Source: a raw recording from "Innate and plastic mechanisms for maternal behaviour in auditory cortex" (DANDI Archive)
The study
The authors image calcium in excitatory or inhibitory neurons of the auditory cortex of female mice while playing pure tones, recorded pup distress calls, or calls morphed to be faster or slower. Virgin females can learn to retrieve isolated pups while co-housed with a mother and litter. The study asks how much cortical sensitivity to pup calls is innate and how experience and oxytocin shape it.

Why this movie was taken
NV21 (C57BL/6) was imaged as a naive virgin and again during co-housing; this session is 24 h after she first retrieved pups. Pup calls with changed intervals between syllables were played; sound times are not stored. The session label contains '51f', listed in the metadata as a prototypical call, so this is probably the call that was morphed. In vivo two-photon imaging of a calcium indicator (type not recorded) in excitatory neurons; brighter means higher calcium, which rises with firing. One grey panel, 3.9 frames per s, 59.14 s, from raw frames 821-1054 of 1220. Running mean of 3 frames (0.8 s), slight smoothing, fixed contrast, gamma 0.7, enlarged 1.5-fold. No motion or bleaching correction; scale not recorded; may be rotated or mirrored.

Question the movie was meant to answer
Which neurons, if any, change in brightness during the recording, when, and how strongly?

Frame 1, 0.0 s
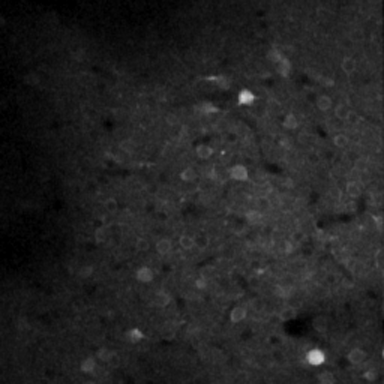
Excitatory neurons of the auditory cortex, probably in the upper layers, sit here in a felt of dendrites and axons crossed by blood vessels, which exclude the indicator and appear as dark gaps. When such a neuron fires, calcium enters through voltage-gated channels and binds the indicator; brightness then rises quickly and decays over roughly a second as calcium is pumped out, so short bursts look smooth here. In this female, a day after her first pup retrieval, the session probes which cells respond to pup calls whose syllable spacing has been altered. Since sound times are missing, no response can be tied to a particular call.

At the start the population looks mostly quiet: many somata are faint rings, with indicator in the cytoplasm around a dim nucleus. A few cells stand out, notably an angular soma with a short process and a round, filled one beside the large vessel-like gap. They may be firing, but a filled nucleus is also typical of cells that overexpress indicator and stay bright regardless of activity; one frame cannot separate these. The moderately bright somata between them are equally ambiguous. The dark flank probably reflects weaker expression or shadowing by overlying vessels, so silence there would say little about its neurons.

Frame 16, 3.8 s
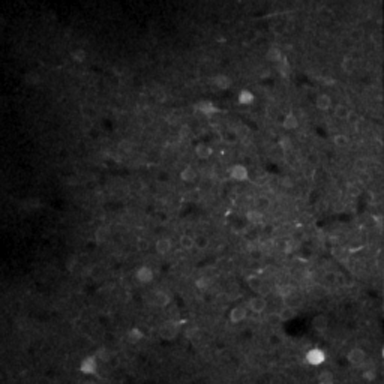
A few neurons change their calcium while most of the population stays at rest. The angular soma peaks near 0.5 s and loses about 40% of its brightness by 3.8 s, and a second small bright soma near the lower edge fades too, as expected if both were clearing calcium after earlier firing. A neighbour of that second cell does the opposite: faint at first, it brightens from about 1.5 s and is roughly two and a half times brighter by 3.8 s, with a short process visible, so it has probably begun firing. The round filled cell beside the large vessel barely changes, favouring the overexpression explanation.

Short stretches of neurite also light up by 3.8 s, scattered far apart, and the neuropil around them brightens slightly. They are probably active dendrites or axons: the tissue stays in register sideways, and far more places gain brightness than lose it, whereas moving to a new depth should hide about as many structures as it reveals. A small focus change remains possible for the faintest somatic rings that come and go, but it does not account for the somatic changes.

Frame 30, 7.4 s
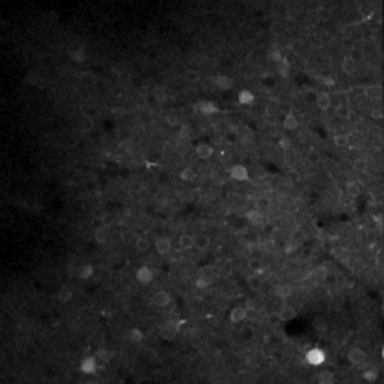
Different neurons take brief, staggered turns rather than firing as one population. The soma near the lower edge that had begun firing stays active: it rises in overlapping steps to a maximum near 6.5 s and has only started to fall at 7.4 s, so it is probably firing repeatedly. Its small tapered neighbour, fading until now, flares for about a second around 4.6 s. Toward the shadowed flank, a faint cell appears by 5.6 s, is strongest near 6.1 s and fades; a second soma nearby brightens from about 6.9 s. A soma above the large vessel doubles in brightness from 5.9 to 6.7 s and is weakening by 7.4 s, probably a short burst.

The earlier neurite flashes mostly fade by about 5 s, as the slight brightening of the neuropil subsides, and others light up near 6.9 s, including a branched stub and a long thin process, probably active axons or dendrites. The brightest round cell is still little changed. With no shared onset, spontaneous firing and selective sound responses both remain possible.

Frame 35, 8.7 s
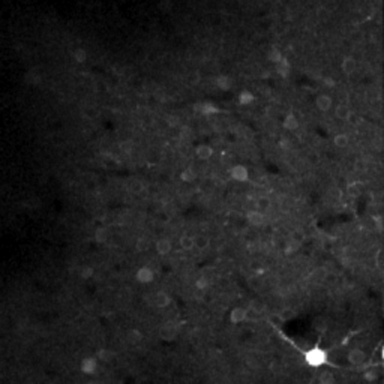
The round neuron beside the large vessel has begun to fire strongly, probably in a train of spikes. From about 7.7 s its soma brightens and its dendrites appear, one running past the vessel and others reaching the opposite way; all strengthen until 8.7 s. Spikes travelling back into the dendrites would open calcium channels there, lighting the soma and its branches together. A nearby branched segment brightens in step, probably a dendrite of the same cell that leaves the focal plane. This corrects my earlier reading: the cell may carry much indicator, but it is not inert. Its soma now saturates the display, hiding the true peak.

Nearby rings hardly change, but a bright body cut off by the field's edge, toward which one dendrite runs, more than doubles between 6.9 and 8.4 s. It may be a second neuron firing with this one, or part of the same cell. The wider neuropil dims slightly meanwhile, which makes distant rings stand out more and argues against a network-wide burst. The small soma toward the shadowed flank that rose near 6.9 s and the branched stub both fade.

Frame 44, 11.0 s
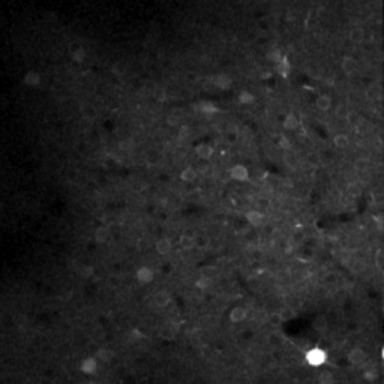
The strongly firing neuron beside the large vessel has probably stopped or slowed its spiking and is clearing calcium. Its dendrites stay bright to about 9.2 s, then fade to faint traces by 11.0 s. The nearby branched segment fades alongside them and is nearly gone by 10.8 s, supporting my guess that it belongs to the same cell. Calcium signals in cortical neurons rise and decay more slowly in the soma than in the dendrites (PMC6974354), but this soma still saturates the display, so its own decline cannot be judged.

Meanwhile, a soma deep in the shadowed flank brightens by 9.2 s, with a thin process visible toward the centre, peaks near 9.7 s and dims slowly, probably a brief burst. The soma near the lower edge, which had been dimming since about 7 s, brightens again by 10.0 s. Several short neurites light up around 10.2 s and persist, joined by 10.8 s by a soma or process near the upper edge, while the neuropil as a whole brightens slightly. Their near-shared onset suggests linked activity beginning to build.

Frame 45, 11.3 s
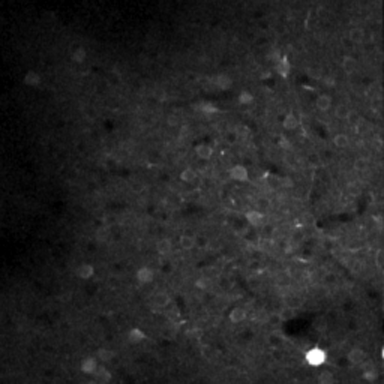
A network-wide burst is beginning: neurons and neurites across much of the field raise their calcium almost together. Within 0.3 s, the soma near the shadowed flank that fired around 7 s becomes a clear disc, the tapered soma brightens with its short process, a third soma appears faintly beside the lower-edge cell, and a central soma and a body near the upper edge strengthen. They probably began firing within a few hundred milliseconds of each other; the running average blurs any finer order. Common input, perhaps evoked by a call, could do this, and so could a spontaneous burst of recurrent cortical activity.

The neuropil brightens with the somata, and almost nowhere does it dim, as expected if spikes are invading the axons and dendrites of many cells, including cells outside the plane. A depth shift would instead lose structures as well as gain them. A long thin process emerges near the branching vessel and short neurites brighten near the field's centre. The strongly firing neuron's soma still saturates the display.

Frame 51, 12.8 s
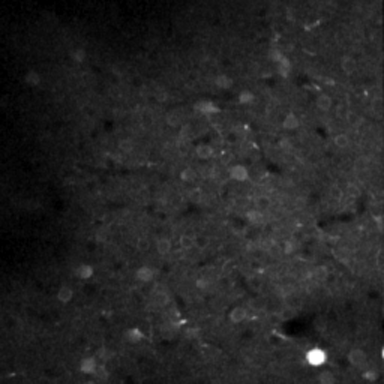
The network-wide calcium rise peaks and begins to clear, cell by cell. At about 11.5 s, the broadest moment so far, the neuropil stands roughly 14% above its level a second earlier, and short neurites shine across the side away from the shadow and along the lower part of the field. Half of the neuropil rise is gone by 12.8 s. The central soma peaks with it and falls within a second; the tapered soma and the faint soma at the lower edge peak near 11.8 s and then dim; the disc near the shadowed flank is still fairly bright at 12.8 s. Similar starts with different decays suggest cells that fired different numbers of spikes, though this does not tell a call response from a spontaneous burst.

The ring appearing near the shadowed flank around 12.5 s is the faint cell that fired near 6 s, so it has probably fired again, a little later. A short, thick process beside the large vessel lights up from 11.5 s and peaks near 12.3 s. The strongly firing neuron's other dendrites stay dark, so this process probably belongs to a different cell. The saturated soma stays unreadable.

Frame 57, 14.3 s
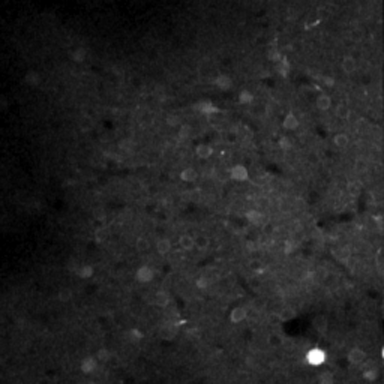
The population is returning toward rest after the network burst, with no strong new somatic firing. On the shadow side, the tapered soma keeps dimming and its side process disappears, while the disc near the shadowed flank, which had outlasted it, weakens mainly after about 13.8 s. The late ring near the flank fades too. All three probably reflect calcium being pumped out, at rates set by how long each cell fired.

The neuropil dims with them: between about 13.3 and 13.8 s short neurites near the field's centre and the process beside the large vessel fade together, and almost nothing brightens. One shared loss of calcium explains this better than tissue leaving focus, which should bring other structures in. As the neuropil darkens, silent somata and small vessels show more contrast, so rings look sharper and dark gaps more open. A neurite near the upper edge is an exception; it peaks only near 13.6 s, so it was recruited late or fired again. The strongly firing neuron's soma still saturates the display, so its recovery cannot be read.

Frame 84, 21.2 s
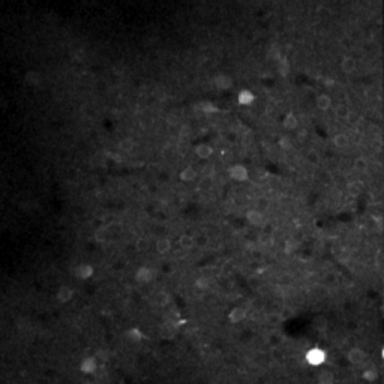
The angular soma, quiet since its early decline, has probably begun firing repeatedly. It more than doubles between 15.9 and 16.9 s, eases, then climbs to its highest near 20 s with fine processes visible, and has eased only slightly by 21.2 s. A single short burst should largely have cleared within that time, so continued spiking is more likely. The flattened soma beside it and nearby rings barely change, so neither focus nor shared activity explains it well.

The round neuron beside the large vessel probably fires again too: its dendrites reappear around 16.6–17.2 s, weaker than at 8.7 s, while its soma remains saturated. The soma above the vessel has a brief burst near 16.6 s. Near the lower edge, the repeatedly active soma fades by about 17.5 s, then brightens abruptly by 18.9 s with a process and slowly declines.

By 21.2 s, the disc near the shadowed flank, the tapered soma and the neurite beside it brighten together again, with the flank ring that joined them late last time. Their repeated pairing hints at shared input.

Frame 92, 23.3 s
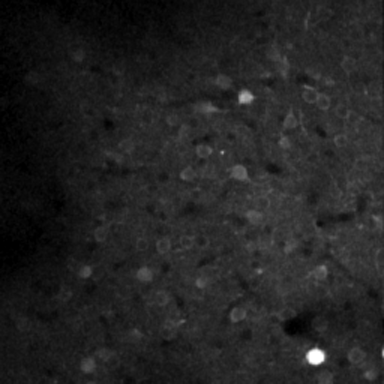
Two cells on the side away from the shadow become active almost together. Between 22.3 and 23.0 s, a soma above the large vessel nearly doubles in brightness, with a process; it is the cell that fired briefly near 6.7 and 16.6 s, and each time it reaches about the same level, as expected for short bursts of similar size. In the same interval a ring with a dark nucleus appears beside a steady ring higher up, thin neurites light near it, and a process beside the triangular soma sharpens. The neuropil around them is dimming at the time, so local calcium entry explains these gains better than tissue sliding into focus, although the ring is faint. Common input could explain the shared onset; so could chance. The angular soma stays bright, with a second peak near 22.8 s, so it is still firing.

Meanwhile the shadow-side group ends its second rise: the tapered soma and bright neurite fade from about 21.5 to 23.3 s, while the disc peaks later, near 22.3 s, repeating its slower earlier decline. The nearby ring fades with them. The saturated neuron remains unreadable.

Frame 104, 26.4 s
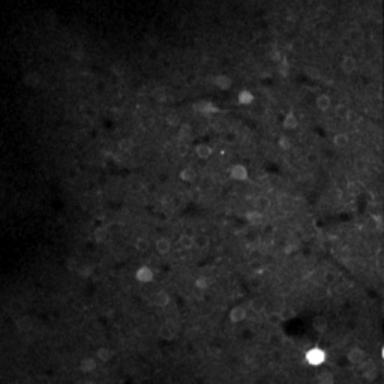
A single neuron on the inner side of the shadow-side group has probably fired a fresh burst. Its soma holds a moderate level until 24.6 s, doubles within a second to a peak near 25.6 s, and by 26.4 s has lost about 40% of the rise, so calcium entered quickly and is already being cleared. Nearby rings barely change, which argues against a depth shift. Meanwhile the disc nearer the shadowed flank fades almost into the background, so these two cells are not driven together here.

The saturated neuron beside the large vessel has probably fired again: dendrites on both sides of its soma reappear by 24.8 s, are clearest around 25.1–25.3 s and fade by 26.4 s, and the bright body cut off by the field's edge rises with them. A separate long, thin neurite appears over the same period near the inner neuron, and may belong to it.

The soma above the vessel and the ring that appeared with it both fade through 23.3–25.8 s, about as fast as calcium clears from other cells here, so a brief shared burst remains the simplest reading.

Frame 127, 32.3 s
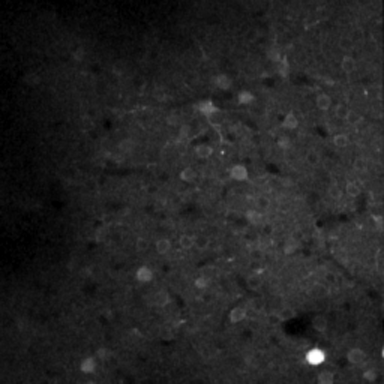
The flattened neuron next to the angular soma has probably just produced a burst that spread into its dendrites. Its elongated soma changes little until 31.5 s; by 32.3 s it is clearly brighter, with a branched process running away from it. Thin, beaded neurites light up on its other sides at the same time and may belong to the same cell. Nearby rings and the triangular soma barely change, so local calcium entry explains this better than refocusing. Spikes travelling back into the dendrites could light soma and branches together, as proposed for the saturated neuron.

The angular soma dims steadily from 26.4 to about 28.7 s, then levels off, as expected once spiking slows; the two are not active together. A soma at the lower edge beside the saturated neuron has a brief burst near 27.4 s. Near the lower shadow-side edge, the repeatedly active soma brightens in two steps, by 29.2 and 30.7 s, and has eased only a little by 32.3 s, suggesting repeated spiking. The inner shadow-side neuron clears most of its earlier burst by about 29 s, then shows a smaller second rise near 31.7 s.

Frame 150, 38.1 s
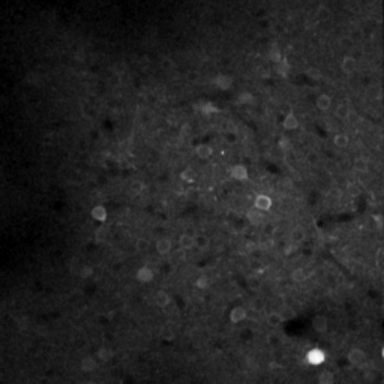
Two widely separated neurons raise their calcium almost together, and the neuropil around and between them rises with them. Between 37.4 and 38.1 s a faint ring near the field's centre more than doubles around its dark nucleus, and a soma at the shadowed flank triples. Over the same frames the neuropil brightens by about a tenth, strongest between the two cells, with almost no place dimming. That points to a regional burst of network activity in which these two somata take part, rather than to refocusing or chance. A call or a spontaneous event could trigger it.

Earlier, a small soma beside the flattened neuron brightens by 33.3 s, peaks near 33.8 s and is almost gone by 36.1 s, as expected for a short burst. The flattened neuron's dendrite fades by about 34.3 s while its soma dims, consistent with calcium clearance. The lower-edge soma returns near baseline by about 35 s.

The round neuron beside the large vessel at last leaves saturation: its soma starts dimming after about 31 s, dips near 35.6 s, then rises again near 36.4 s, probably with a further, smaller burst.

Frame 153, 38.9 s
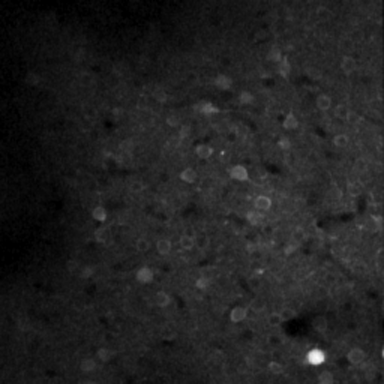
The regional burst is ending: the two neurons that rose together lose brightness together, and the neuropil around them falls back at the same time, as expected once spiking stops and calcium is pumped and buffered. The central ring stays bright to 38.4 s, then drops, losing more than half of its rise by 38.9 s, though it still outshines most rings; the soma at the shadowed flank peaks near 38.4 s and falls over the same frames. The neuropil returns to its earlier level within about 0.8 s, while both somata are still above theirs. Thin axons and dendrites have more membrane for their volume, so they probably clear calcium first.

Tissue movement would be a poor explanation, because nearly every part of the neuropil dims and almost none brightens. The cluster of bright specks that disappears with the burst, perhaps neurites or boutons, probably belongs to the same activity. The filled soma closest to the central ring hardly changes. The shared rise and fall of two somata and the neuropil between them makes synchronous firing more convincing, although one event cannot show what triggered it.

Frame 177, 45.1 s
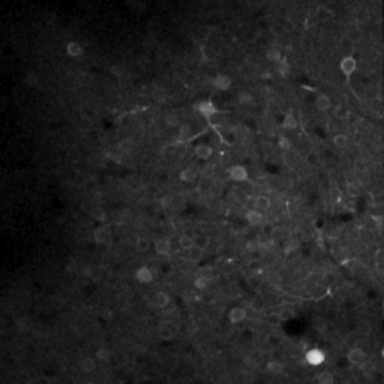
A scattered set of cells has just become active within about a second. Between 44.0 and 45.1 s, the flattened neuron brightens by about half and its branching dendrites appear, probably because spikes invade them. A previously faint ring high on the side away from the shadow doubles, with a long process; a ring high in the shadowed flank triples, peaking near 44.8 s; and neurites light up at scattered sites, including a long curved one above the large vessel. Many somata between them stay steady and the neuropil as a whole does not rise, so this looks like several individual cells firing close together rather than a field-wide burst. The lower-edge soma beside the round neuron peaks at 44.0–44.3 s, slightly earlier.

Before this, the regional burst repeats. The central ring and shadowed-flank soma rise together again by 39.9 s, higher than the first time, the neuropil between them brightens with them, and a faint ring near the upper shadow joins; all largely fade by 42.0 s. Repetition after under two seconds makes shared drive convincing. The round neuron's soma, no longer saturated, keeps dimming slowly.

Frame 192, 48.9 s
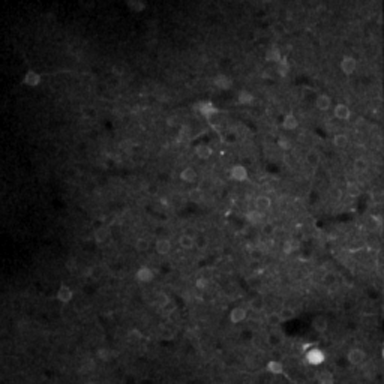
Smaller, staggered bursts follow the scattered activation. By 46.3 s the flattened neuron's dendrites, the long curved neurite and the high shadowed-flank ring have largely faded, while the flattened soma dims less, consistent with thin processes clearing calcium faster. At about 48.1 s the high ring away from the shadow and the central ring peak together, each probably with a second-long burst. The central ring's usual partner at the shadowed flank rises only slightly then, so their pairing is not obligatory. The angular soma has a small rise near 47.4 s.

By 48.9 s a further group is starting. Two other flank cells that fired once early in the recording reappear, one with a long process; the flattened soma brightens again with its dendrites; and neurites and neuropil on the side away from the shadow rise with them.

The lower-edge soma near the round neuron fires twice, peaking at 46.8 and 48.9 s, with a process visible. A bright crescent against the round soma appears from about 48.4 s, perhaps a neighbouring cell or dendrite. The round soma itself is below saturation and still dimming slowly.

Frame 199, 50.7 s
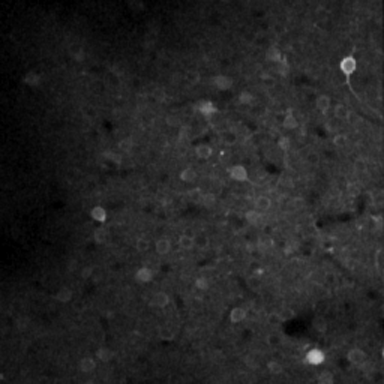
The ring-shaped neuron high on the side away from the shadow has probably just fired its strongest train of spikes, the third burst since 45 s, with calcium entering its dendrites as well as its soma. It sits near rest at 49.7 s, doubles by 50.2 s with a long process, and is more than three times its resting brightness by 50.7 s, with a second short process at the opposite pole. Its nucleus stays darker than the cytoplasm, as expected for an indicator largely excluded from it. The shadowed-flank soma that earlier fired with the central ring triples in the same half-second, and the neuropil brightens with them, so this is probably another shared burst; the central ring joins only weakly.

Just before, a different group finishes. The flattened neuron and the lower flank soma peak near 49.4 s, then the flattened neuron's dendrite, scattered neurites and the neuropil fade, with the lower-edge soma, the other flank soma and the crescent beside the round soma. Almost nothing brightens between 49.2 and 49.7 s, so this looks like shared calcium clearance rather than movement.

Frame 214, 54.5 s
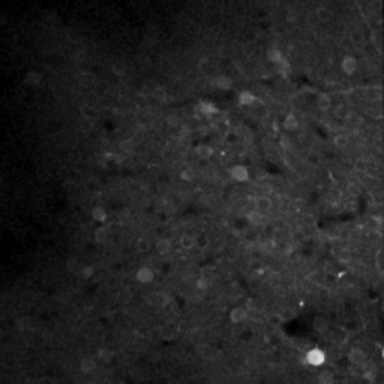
Several recently active neurons fire once more and then clear calcium together. The high ring stays bright to 51.2 s, has a shoulder near 52.5 s and dims to a modest disc by 54.5 s, while its long process is gone by about 53.3 s, as expected if thin dendrites clear faster than the soma. The central ring and the shadowed-flank soma peak together again near 52.2 s, with the faint ring near the upper shadow that had joined them near 40 s; the flank soma decays more slowly. The disc lower in the flank follows near 53.0 s and largely fades. This recurring membership suggests a small group with shared input.

The round neuron beside the large vessel, which had dimmed by 53.5 s to below its starting level, then brightens again within about 0.8 s, so it has begun a new burst. At nearly the same time, from 54.0 s, the angular soma brightens sharply with a process while the flattened soma beside it does not. A long neurite and scattered bright segments also appear, probably active axons or dendrites.

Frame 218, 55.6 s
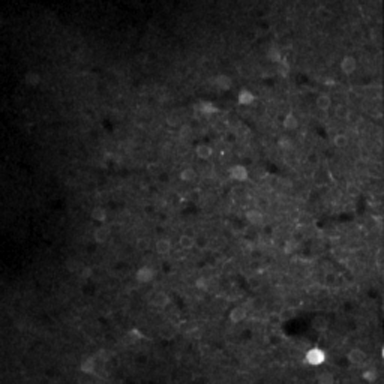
A second broad network burst is building, led by a few cells. The round neuron beside the large vessel climbs to a peak near 55.0 s, about 70% above its low at 53.5 s, with its dendrites faintly visible again, and the bright body at the field's edge rises with it; both then start to ease. The angular soma reaches its own peak by 55.0–55.3 s while its curved process fades, consistent with faster calcium clearance in thin processes. At the lower edge of the shadow side, the repeatedly active soma brightens from about 54.8 s with a process, and the tapered soma that took part in the earlier shadow-side bursts becomes clear at 55.6 s.

From about 55.0 s the neuropil brightens over much of the field, most strongly below the centre and around the branching vessel. Far more places gain than lose, so calcium entry into many axons and dendrites explains this better than tissue moving in depth. Against brighter neuropil, silent somata and vessels show up as dark gaps and some rims are lost. A small focus change could add to this.

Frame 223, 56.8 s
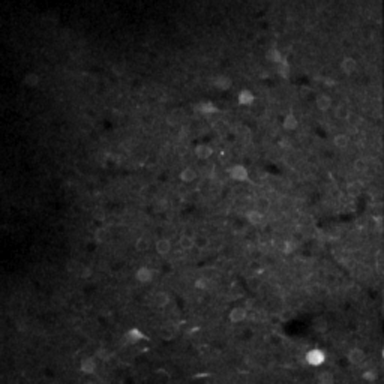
The broad burst peaks and collapses within about a second. The neuropil is brightest at 55.8 s, almost as widespread as the burst near 11.5 s, and has lost most of its gain by 56.8 s, with nearly no place brightening, as expected when many axons and dendrites clear calcium together. Long and short neurites around the branching vessel and below it light and fade with it.

The tapered soma at the lower, shadow-side edge is strongly recruited. It brightens steadily to about 56.2 s, roughly five times its level a second earlier, with a process tapering away from it, and has eased by about a sixth at 56.8 s. The neighbour and the bright neurite that rose with it near 11.8 and 21.2 s rise again, so these probably form a recurring group; the disc near the shadowed flank does not join this time. Short neurites beside it may be its own dendrites or active processes of other cells.

The nearby repeatedly active soma dips near 56.3 s and recovers by 56.8 s, and the angular soma does the same, so both probably fire again. The round neuron dims.

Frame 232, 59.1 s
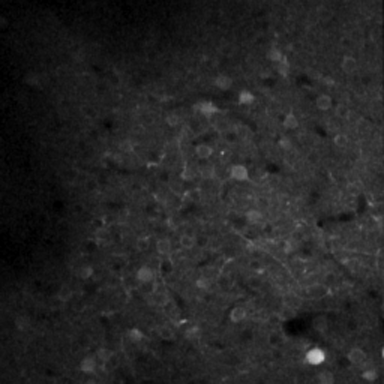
Calcium rises in a widespread mesh of thin axons or dendrites just as the recording ends. From about 58.6 s, and more strongly by 59.1 s, long curved and beaded neurites appear through the field's centre and toward the branching vessel. The neuropil brightens with few places dimming, so this is probably another network burst starting, smaller so far than those near 11.5 and 55.8 s. Only a few somata rise with it, weakly, including the disc near the shadowed flank, so the branches may belong largely to cells outside the plane. Some rings lose their rims, as expected against brighter neuropil, though a small focus change may add to it. With so few frames, no decay can be followed.

The tapered cell's burst ends first. A process running toward the lower edge is visible by 57.3 s, supporting calcium entry into its branches, but it fades after 57.9 s; the soma dims fastest before 57.9 s and more slowly after. The flattened soma has a small burst near 58.1 s, with its dendrite faintly visible. The angular soma peaks again near 57.3 s and stays moderately bright.

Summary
Excitatory neurons in auditory cortex spike, calcium enters the soma and often the dendrites, and the indicator brightens until calcium is cleared. Here most neurons stayed near rest while a changing minority fired, some in brief, staggered bursts and some in shared ones. The round neuron beside the large vessel lit its soma and dendrites at 7.7–8.7 s, fired again near 16.6, 25 and 36 s, dimmed below its starting level by 53.5 s, and fired once more at 55.0 s. The angular soma cleared an early burst, then fired repeatedly from 16 to 23 s and again from 54 s. Three kinds of shared event stand out. The neuropil rose over much of the field at 11.5 and 55.8 s; a region around the central ring and the shadowed-flank soma rose at 38.1 and 39.9 s; and several separate cells fired close together at 44–45 s. A high ring had its strongest burst at 50.7 s, and a fine mesh lit up as recording ended. Tissue stayed in register sideways, and the shared changes went almost wholly one way, up and then down, unlike movement in depth.

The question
Partly answered. About two dozen neurons changed, most for one to a few seconds. The clearest, with peak brightness relative to their own resting level in the picture (local background included, contrast curve undone), are the angular soma (0.5 and 20 s, about 4–5 times), the tapered soma (11.8 and 56.2 s, 5 times or more), the shadowed-flank soma (38.4, 40.0, 50.7 and 52.2 s, up to about 5 times), the high ring (50.9 s, about 4 times), the central ring (38.1, 39.9, 48.1 and 52.1 s, up to about 3 times) and the inner shadow-side neuron (25.6 s, about 2 times). The round neuron's soma saturated from about 8 s into the mid-30s, so its largest change is only a lower bound. Small focus changes leave some weaker rises uncertain. Without sound times, the movie cannot show whether any rise was a response to a call.

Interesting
1. The round neuron stayed at the display ceiling for over 25 s, yet its dendrites flashed only at 8.7, about 17 and 25 s. Repeated bursts kept refilling it, and after 36 and 55 s it still dimmed over several seconds, while other cells cleared in about one to two. Slow clearance fits a soma loaded with indicator, which itself buffers calcium. The repeated bursts are well supported, the cause of the slow decay is not. Lower-gain imaging with cell-attached recording would test it.

2. The shared bursts used different territories: the region between the central ring and the flank soma at 38.1 and 39.9 s, and the lower field with the tapered soma and its neighbour at 11.5 and 55.8 s. This suggests at least two recurring groups. In another neuron type, neuropil calcium reads out collective spiking (PMC6338468); the same is likely but untested here. Confidence is moderate. Correlations over the full session, against shuffled traces and with sound times, would show whether calls select between them.

3. At 59.1 s long, beaded neurites lit up while few somata rose. These could be axons or dendrites of out-of-plane cells entering another network burst. Confidence is low to moderate, with only the last frames available. Later raw frames would show whether they decay, and volumetric imaging with a static second fluorophore would identify their source and control for focus (PMC7318612).

